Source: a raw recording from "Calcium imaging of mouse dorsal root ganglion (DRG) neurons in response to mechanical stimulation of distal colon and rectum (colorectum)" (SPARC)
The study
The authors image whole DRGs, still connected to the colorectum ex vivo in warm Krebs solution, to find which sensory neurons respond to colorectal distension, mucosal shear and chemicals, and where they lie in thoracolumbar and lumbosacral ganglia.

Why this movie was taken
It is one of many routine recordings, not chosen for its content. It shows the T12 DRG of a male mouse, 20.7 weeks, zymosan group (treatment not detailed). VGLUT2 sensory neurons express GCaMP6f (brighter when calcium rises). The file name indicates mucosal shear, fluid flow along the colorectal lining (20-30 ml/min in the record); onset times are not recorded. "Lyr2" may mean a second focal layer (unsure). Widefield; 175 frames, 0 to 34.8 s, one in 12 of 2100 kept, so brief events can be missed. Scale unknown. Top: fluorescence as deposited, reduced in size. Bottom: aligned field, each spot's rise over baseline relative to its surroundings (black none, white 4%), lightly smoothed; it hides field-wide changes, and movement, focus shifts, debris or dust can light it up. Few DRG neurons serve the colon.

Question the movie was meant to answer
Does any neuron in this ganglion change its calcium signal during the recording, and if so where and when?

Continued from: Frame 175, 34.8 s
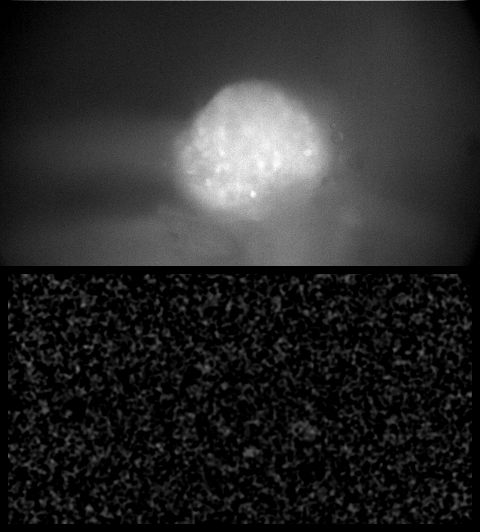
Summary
DRG neurons carry signals from peripheral tissue to the spinal cord. When spikes invade the soma, calcium enters and GCaMP6f brightens; pumps and buffers then restore baseline. Here activity was sparse and staggered. The main lower-left neuron was raised at 0.0 s, dipped at about 2 s, climbed to about 6% above baseline at 5.4 s, declined from about 7 s with a small recovery near 12 s, and was almost back by 14.4 s, with a slight rise at 17.8 s. Its neighbour was a separate, transient cell, peaking near 2.8 s and gone by 5.0 s. A central neuron rose weakly at 6.2 s and peaked at 7.6 to 7.8 s. Right of centre, one neuron sagged slowly by about 1% over most of the recording; its partner rose at 1 to 2 s and faded by about 7.4 s. Near the lower right margin a small cell brightened at 19.4 to 21.6, 24.2 to 24.8 and 32.8 s, and another briefly at 31.8 s, among broader, blurred signal. A lower central neuron climbed to about 2% by 34.4 s. The ganglion shifted at 4.8 to 6.0 s, made an excursion at 22.0 to 22.8 s with wide darkening, and stepped at 26.8 to 27.2 s; otherwise it held still.

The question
Yes. The main lower-left cell, its neighbour, the central neuron and the second right-of-centre cell very probably change their calcium, at fixed soma-sized sites while the ganglion is mostly still. The compact lower right cells (19.4 s onward) and the lower central cell (from about 32.4 s) are probable. The broad lower right patch (from 21.8 s) is unresolved, and the upper left edge signal is best read as debris or loose tissue. In a distension recording of the same focal layer, the neighbour, the central, both right-of-centre, one lower right and the lower central site also brighten, at different times, which supports real neurons. Without the flow onset, no response can be assigned to shear, nor any cell to the colon. One recording cannot show a zymosan effect.

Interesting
1. The main neuron kept its calcium raised for about 14 s, yet shows only a slight brief rise in the distension recording. That could suggest a shear-preferring mucosal afferent, but such afferents are usually silent at rest and answer with a brief burst (PMC6288476), and this cell was already active at 0.0 s. A spontaneously active afferent fits at least as well. I am confident of the sustained signal but not its cause. Repeated timed shear with no-flow controls, plus recording from its axon, would test this.

2. Two neighbouring lower-left neurons changed in opposite directions: the main cell dipped as its neighbour rose, then climbed as the neighbour fell. They are distinct sites, and in the distension recording the neighbour is strongly active while the main cell stays near baseline, so independent afferents are likelier than cells coupled through satellite glia. One such alternation could be chance. Full-rate imaging with separate soma traces, then gap-junction block, would help.

3. The displacements were few and brief, but broad gains and losses also appeared between them, and the surroundings dimmed by about 2% from about 20.5 to 23.5 s and again after 29.4 s, unlike two other recordings of this ganglion. Gut contraction tugging on the nerve, flow disturbing the bath or stage drift are guesses. Filming the gut simultaneously and relaxing its muscle would test this, with a calcium-insensitive marker to separate optical changes from firing.

